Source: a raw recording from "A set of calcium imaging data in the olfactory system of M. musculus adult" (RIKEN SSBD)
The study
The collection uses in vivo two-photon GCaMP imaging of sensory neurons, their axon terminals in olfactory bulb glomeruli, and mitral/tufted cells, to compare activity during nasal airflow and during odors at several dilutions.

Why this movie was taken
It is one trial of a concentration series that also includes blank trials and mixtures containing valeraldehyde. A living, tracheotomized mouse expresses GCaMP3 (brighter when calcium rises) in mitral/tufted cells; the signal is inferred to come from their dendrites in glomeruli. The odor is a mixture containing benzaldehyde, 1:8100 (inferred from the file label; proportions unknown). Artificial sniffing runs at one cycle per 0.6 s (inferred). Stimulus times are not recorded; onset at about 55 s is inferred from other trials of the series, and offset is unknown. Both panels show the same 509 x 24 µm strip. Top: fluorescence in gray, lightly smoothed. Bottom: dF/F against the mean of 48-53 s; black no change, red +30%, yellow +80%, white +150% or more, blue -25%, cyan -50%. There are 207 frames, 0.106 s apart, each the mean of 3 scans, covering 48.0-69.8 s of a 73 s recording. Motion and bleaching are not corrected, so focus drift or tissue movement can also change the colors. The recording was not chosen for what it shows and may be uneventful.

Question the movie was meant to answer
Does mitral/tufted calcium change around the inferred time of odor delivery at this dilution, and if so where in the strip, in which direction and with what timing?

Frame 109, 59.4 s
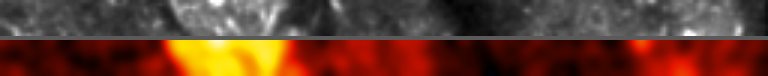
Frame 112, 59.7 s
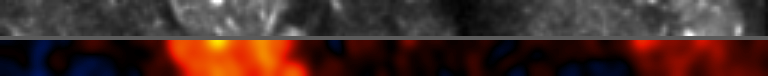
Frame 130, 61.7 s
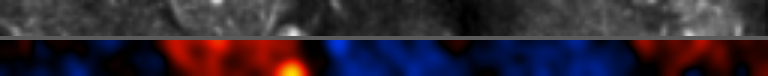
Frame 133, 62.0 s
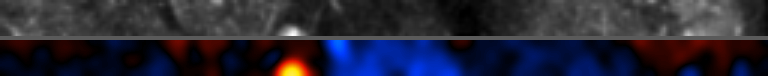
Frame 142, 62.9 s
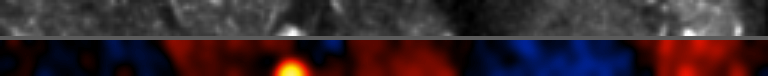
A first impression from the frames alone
A juxtaglomerular body rises over seconds, keeps rising after the tufts empty, and outlasts the odor response. Seen: the body emerges in place from about 57 s and keeps climbing while the adjacent tufts collapse at 61.3-62.0 s. It peaks near 63 s at about 80-90%, does not follow the 0.6 s sniff, and has almost faded by 69.8 s. Known: GCaMP3 clears in a few hundred ms in the tufts beside it, so indicator kinetics alone do not explain a rise of several seconds. Inference: a juxtaglomerular soma (perhaps an external or superficial tufted cell) integrates the sniff bursts through prolonged spiking, persistent current, store release or slow somatic calcium extrusion. It could then hold a trace of the odor after its glomerulus is silent. The notes report a similar course in other odor trials and a weak one in the no-odor trial. A slow focus change that brings a bright cell into the plane remains possible.

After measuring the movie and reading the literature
A cell body lights up late, outlasting odor
Beside an odor-driven glomerulus, one cell-sized body hardly changes for about two seconds and then brightens slowly; in 3 of 4 odor trials it peaks after about 61.5 s, when the odor seems to end, and it also brightens, weakly and late, in the one trial labelled no-odor.

What could not be tested comes first: there is no red reference, z-stack, cell marker, spike recording or change of odor duration. Focus in depth, cell class and offset drive therefore remain open, and all trials show one cell in one mouse.

The observation is right. In the main trial the glomerulus jumps at 55 s, pulses with each sniff and is back at baseline by 62 s. The body changes little for two seconds, climbs from about 57 s, peaks at +180% at 63.0 s and has nearly faded at 69.5 s. Its sniff modulation is about 3% of its peak. A slow late rise appears in 5 of 5 trials, weakest in the one blank. It peaks after 61.5 s in 4 of 5; Bz 1:100 peaks earlier.

The body is not strictly silent at first. Without neuropil subtraction it shows a small immediate step in every odor trial, which full subtraction removes. This may be stray light or a small early response.

Movement in the plane is too small to matter: a 1 um shift would change the body by at most 14%. The body is visible beforehand and keeps its shape in the dilute trials. In the 1:100 trials the shape match on the fall is poorer, 0.89-0.93, and it widens slightly, so a focus contribution is not excluded. Smoothing, three-scan averaging and the color scale change size, but cannot make a rise of several seconds, since sniffs remain visible beside it.

The proposed integrator is only partly supported. Without delay, summing the adjacent glomerulus fits 2 of 4 odor trials moderately (R2 0.66-0.67) and fails in the other two and in the blank. In the blank that glomerulus is silent, although glomerulus 2 responds, so airflow or residual odor may have acted; a spontaneous event is also possible. At 1:100 the body falls while the glomerulus stays raised, in 2 of 2 trials. The fall varies from 2.0 to 4.3 s, so removal kinetics alone do not set it.

The rise steepens near 61.5 s in 3 of 5 trials, as if an offset drive were added; two trials do not show this. A pure OFF cell is unlikely, as 70-88% of the peak is reached by 61.3 s in 4 of 4 odor trials.

My reading is a juxtaglomerular cell with its own delayed network drive; glia with leaky expression is the main rival. Published work makes a typical tufted cell unlikely, since those are fast without off-responses, while slow responses are known in mitral cells and glomerular interneurons. This is one repeated example of a known kind. The source paper was not available.

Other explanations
1. Glomerulus-1 sniff integrator (first reader), about 15%. For: slow rise, weak sniff locking, moderate no-delay fits in 2 of 4 odor trials (R2 0.66-0.67), small early slope in the main trial. Against: fails in both 1:100 trials and the blank.
2. Astrocyte or other glia with leaky expression, about 25%. For: seconds of delay, slow decay, published responses to 10 s odors. Against: labelling said to be mitral/tufted, compact body. Not tested.
3. Focus or tissue movement, including blood-flow swelling, about 10%. For: no reference; body widens 9.2 to 10.6 um; brightness centroid moves about 1.1 um left; peak-to-fall shape match only 0.93 in Val 1:100 and 0.89 in Bz 1:100, and left/right balance changes there (0.91 to 1.68; 0.59 to 1.05). Against: one shape in the dilute trials and blank, no registered whole-pixel shift in the blank, body recovers at 1:100 while a 0.5-1 um shift persists.
4. Slow indicator or extrusion alone, about 3%: does not explain the delay or variable decay.
5. Light bleeding from the glomerulus: may make the small early step, not the late rise (under 1%).
6. Pure OFF cell, about 8%: for, late blank peak with only 29% of it reached by 61.3 s; against, 70-88% of peak is reached by 61.3 s in 4 of 4 odor trials.
7. Spontaneous slow event in the blank: not excluded.

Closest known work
NEAREST: PMC4219419 (opened): GCaMP3/5 with 15 s odors; mitral cells and glomerular interneurons include slow-rise, slow-decay responses, about 25% peak within 3 s, mitral latencies are usually 0.5-2 s or later, some mitral cells show off-responses; tufted cells are fast, no off-responses in almost 1000 pairs. Caption of Fig. 8C-F suggests similar traces. Left as new: only that one juxtaglomerular body in a mitral/tufted recording repeats a late rise in 5 of 5 trials while the adjacent glomerulus follows another course.
PMC3578271 (opened): juxtaglomerular OFF neurons (3%) shown by varying duration; discusses astrocytes. Here the rise starts before the presumed offset, and duration was not varied.
PMC6597857 (opened): diverse sister somata, single inhalations. PMC3610170 (opened): population dynamics, offset responses with sniff bursts. PMC6620393 (opened): vasopressin cells, longer-latency excitation, slices. PMC2922004: tried, not available. PMC8059884 and PMC5890244: search results only, not opened.

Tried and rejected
Corrections to my first draft after a further test: a statement that 40-60% of the rise precedes 61.5 s was wrong (about 70% in the dilute odors); 'zero early slope in all trials' held only after ring subtraction; a concentration rule for decay was dropped because the blank is intermediate.
Movement: registration, sub-pixel fit, shape comparison and simulated 1 um shift; in-plane motion rejected, z-focus untestable. The blur coefficient varies with activity and was not used. Fiber contrast fell from 9-8 to 3-4 in the two 1:100 trials, where its neighbor glomerulus 2 is suppressed, so it is no clean focus measure.
One spatial component explains 97-99% of patch variance in three odor trials but only 86% in Bz 1:100 and 89% in the blank.
Ring subtraction at 0, 50 and 100%: late rise, peak time and steepening survive all three. Ring itself rises late in three odor trials, so it contains some body light.
Drivers: no single one fits all trials; glomerulus 2 with delay gives R2 0.69-0.85 but needs 4-5.6 s.
Saturation: at most 9% of body pixels (Val 1:2700), so its peak may be slightly clipped.
Other pixels with this course: none in the main trial, 47 in Val 1:100, mostly beside the body.
Trial correlation: 0.99 between dilute odors, 0.92-0.94 with the blank, 0.47-0.71 between dilute and 1:100.

